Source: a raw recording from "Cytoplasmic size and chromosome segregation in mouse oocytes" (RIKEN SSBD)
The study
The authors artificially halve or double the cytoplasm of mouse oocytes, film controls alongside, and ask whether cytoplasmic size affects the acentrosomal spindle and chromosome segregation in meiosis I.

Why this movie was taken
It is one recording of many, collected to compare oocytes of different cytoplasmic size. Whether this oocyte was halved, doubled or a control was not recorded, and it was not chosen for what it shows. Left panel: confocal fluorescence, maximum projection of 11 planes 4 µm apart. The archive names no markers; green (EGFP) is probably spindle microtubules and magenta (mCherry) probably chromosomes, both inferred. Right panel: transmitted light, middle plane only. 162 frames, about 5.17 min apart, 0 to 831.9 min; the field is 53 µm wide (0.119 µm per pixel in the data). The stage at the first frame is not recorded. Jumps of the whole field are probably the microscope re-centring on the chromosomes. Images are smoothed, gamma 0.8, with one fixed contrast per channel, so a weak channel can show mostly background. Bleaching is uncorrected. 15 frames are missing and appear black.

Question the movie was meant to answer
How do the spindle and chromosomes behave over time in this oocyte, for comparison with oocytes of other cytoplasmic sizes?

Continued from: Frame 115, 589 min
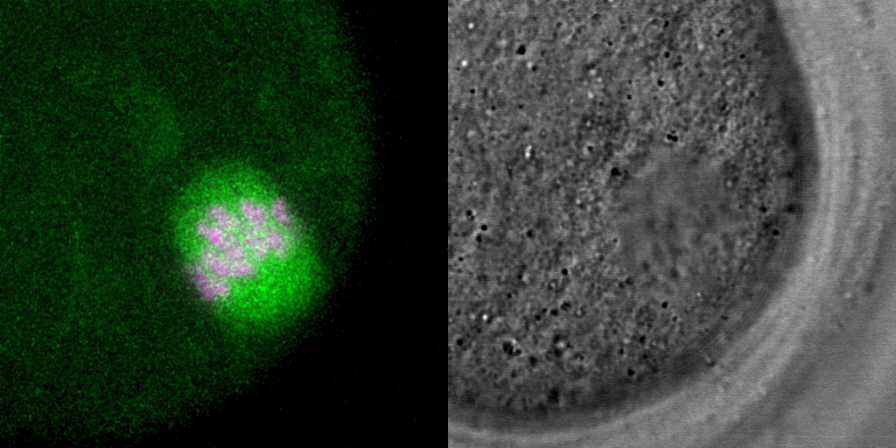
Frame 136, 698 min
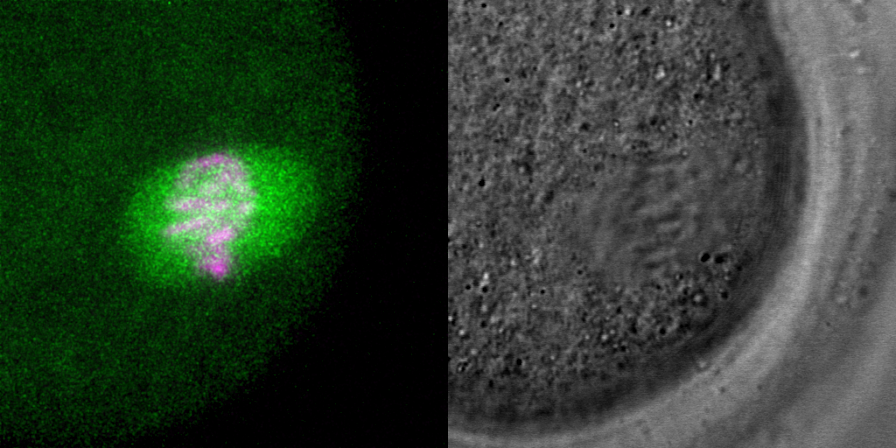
The oocyte is still in metaphase I, about 11 h after envelope breakdown, but its spindle has backed away from the cortex slightly and swung its leading pole toward a neighbouring stretch of it. The axis turns roughly 60° or more, mostly between 610 and 641 min. The organelle-poor zone and rods turn too, while the spindle keeps almost the same position round the cell, which argues against rigid in-plane rotation of the whole oocyte. Uneven actin-based forces could rotate a spindle not yet anchored at the cortex.

The chromosomes go from about 13 µm from the cell outline at 589 min to 17 µm at 641 min, then lie 13 to 16 µm from it at 677 to 698 min. The leading pole is about 6 µm from the edge at 641 min and about 5 µm later, so the earlier approach has not been held. The turn carries the axis through the direction of the cortex and out to about 45° on the other side, so it is not lining up for division. Spindle length is again about 22 to 23 µm and brightness more even, so the earlier shortening was probably partly tilt.

Central bivalents form long axial rods across the equator without a gap, so homologues probably remain joined under tension. One flank body still protrudes beyond the microtubules; whether it sustains checkpoint signalling cannot be told.

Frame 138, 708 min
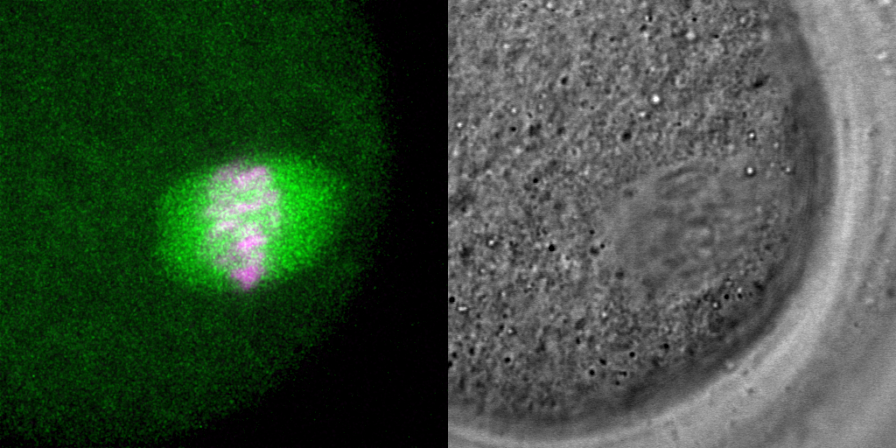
The oocyte is still in metaphase I, about 11.1 h after envelope breakdown, with its bivalents drawn into a slightly tighter equatorial band. The band shortens along the spindle axis from about 10 to 9 µm, as rods reaching toward the inner pole retract or become less distinct. Pole-directed forces may be balancing better across the plate, but tilt could also shorten the rods, and the similar tightening at 346 min did not last. No gap opens between homologue sets, so cohesin probably still holds the chiasmata and anaphase has not begun.

The spindle stays about 22 µm long, its leading pole still about 5 µm from the cortex, so neither migration nor elongation resumes. Its microtubule signal brightens by about a tenth, but the cytoplasm brightens just as much and both spindle halves alike, and the vesicles in the middle plane also change. A different imaging depth is therefore more likely than added polymer. The flank body remains at the spindle's margin, protruding little if at all less than before.

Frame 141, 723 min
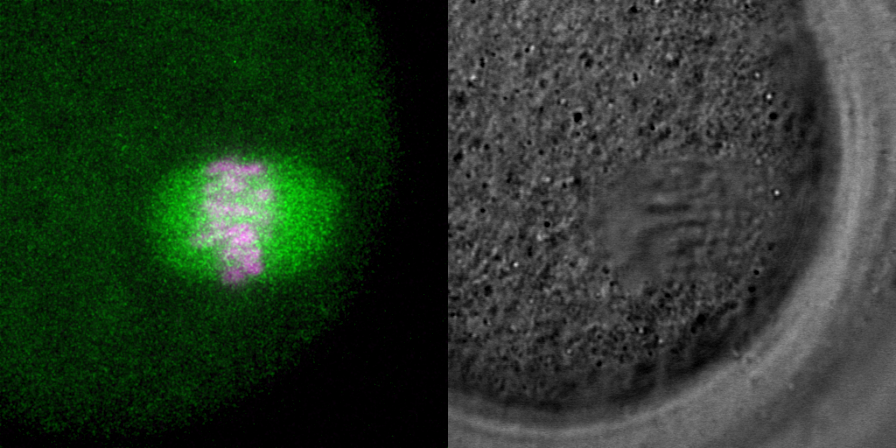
The oocyte remains in metaphase I, about 11.4 h after envelope breakdown, with its bivalents still shifting within the plate. The tighter band of 708 min was not a step toward lasting alignment: by 713 min chromatin reaches further toward the inner pole and the band is again about 10 µm deep. At 718 min one long rod still extends that way, and by 723 min most chromatin is back within about 9 µm. Unequal, fluctuating pulls on kinetochores probably drive this, though changing tilt contributes to the apparent depth.

Axial rods sharpen in transmitted light and no gap crosses the equator, so homologues are probably under tension but still joined. The protruding flank body becomes broader and less compact by 723 min, perhaps by stretching, turning or overlapping a neighbour.

The spindle axis swings by roughly 10° to 15°, without clear elongation or approach to the cortex. Its microtubule signal falls back together with the cytoplasm, which supports an imaging-depth change rather than real gain and loss of polymer.

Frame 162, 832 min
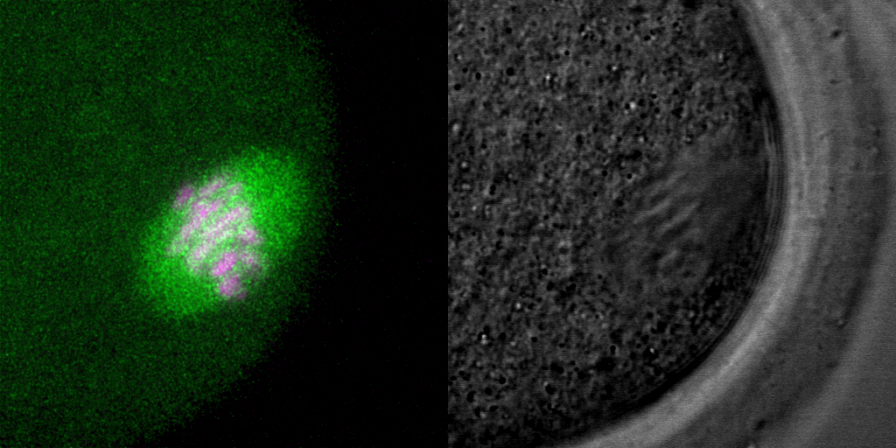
The oocyte ends the recording still in metaphase I, about 13.2 h after envelope breakdown, with its homologues apparently still joined. Central bivalents remain axial rods crossing the equator without a gap, and compact bodies persist at one flank. Three other oocytes from the same study part their homologues roughly 6.5 to 9.5 h after breakdown, so this cell is delayed or arrested. Persistent checkpoint signalling, insufficient APC/C activity or imaging stress could explain that, but none is visible here.

The spindle now lies close against the cortex. Its nearest microtubules come within about 1.5 to 2 µm of the cell outline by 770 to 780 min, stay near 2 µm through 822 min, and are about 3 µm away at 832 min; by 796 min the organelle-poor zone almost reaches the cell edge. The axis turns by roughly 40°, mostly between 760 and 796 min, and ends only about 25° from parallel to the cortex, with one pole a little nearer. This is poorly placed for cutting off a small polar body, which needs one pole pointing outward. A dark patch appears to move the same way along the cell edge while the spindle keeps nearly the same position round the cell, so rigid in-plane rolling cannot explain the turn alone; out-of-plane rolling or actin-driven turning could. The spindle stays about 20 to 23 µm long, without anaphase elongation, and no polar body forms in view.

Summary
This oocyte builds a spindle without centrosomes, then holds it in metaphase I. It begins with an intact germinal vesicle (0 min), which breaks down between 36 and 41 min, probably through Cdk1 activity. Chromatin gathers, and by 67 min microtubules grow beside and within its arch, probably from MTOCs and Ran-GTP-driven assembly. They form a ball by 103 to 134 min, with bivalents spread over it. The ball stretches slowly, then faster from 150 to 165 min, into a broad-ended barrel, and by about 238 min most bivalents form an equatorial band. They then stretch along the spindle axis, probably because kinetochores pull toward opposite poles while chiasmata and cohesin resist. The plate tilts, deepens and recovers repeatedly. The spindle is about 25 µm long at first and mostly 20 to 23 µm after about 530 min, partly through tilt. It comes close to the cortex from about 530 to 589 min, backs off by about 4 µm, and lies close again from about 770 min, ending nearer parallel than perpendicular to the cortex. Homologues still appear joined at 832 min.

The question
Partly. Spindle assembly and alignment are clear: the ball (134 min), bipolarisation (150 to 165 min), the aligned band (238 to 289 min) and its later fluctuations (346, 398, 481 min). Closeness to the cortex is supported at 589 and 770 to 832 min. From about 150 to 520 min, however, the spindle probably lay above or below the oocyte's widest plane, so its true distance from the cortex is unknown and rolling may explain part of the approach. Segregation is not answered, because no anaphase or polar body appears by 832 min, about 13.2 h after envelope breakdown. Cell and spindle size can be compared: this oocyte is about 70 µm across, against about 60 µm for two others in the set. The effect of cytoplasmic size cannot be judged from one cell of unrecorded treatment, and neither kinetochore attachment nor checkpoint activity is visible.

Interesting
1. The oocyte stays in metaphase I although its bivalents look aligned and stretched, while three other oocytes of the set enter anaphase roughly 6.5 to 9.5 h after breakdown, one of them with the same date in its file name. The checkpoint may remain active or APC/C activity may be low; imaging stress is less likely if the others received the same light, but is not excluded. The delay is clear; its cause is unknown. Mad2 and securin reporters, Mps1 inhibition and light-dose controls would test this.

2. Compact chromatin repeatedly lies at or beyond the spindle flanks (346, 481, 698 min). It could be poorly attached bivalents or large bivalents whose arms extend outward. I am fairly sure of the position, but not that it is the same bivalent throughout. Kinetochore tracking and cold-stable microtubule staining would tell.

3. The spindle nears the cortex only several hours after alignment, does not stay there at first, and keeps turning: by roughly 60° between 610 and 641 min and 40° between 760 and 796 min. Its position round the cell hardly changes during either turn, so rigid in-plane rolling does not explain them. Cortical forces may develop late or act unevenly on an unanchored spindle. I am moderately sure of the approach, and less sure of its mechanism. Three-dimensional tracking with labelled actin, and Formin-2 or myosin inhibition, would separate migration from rolling.

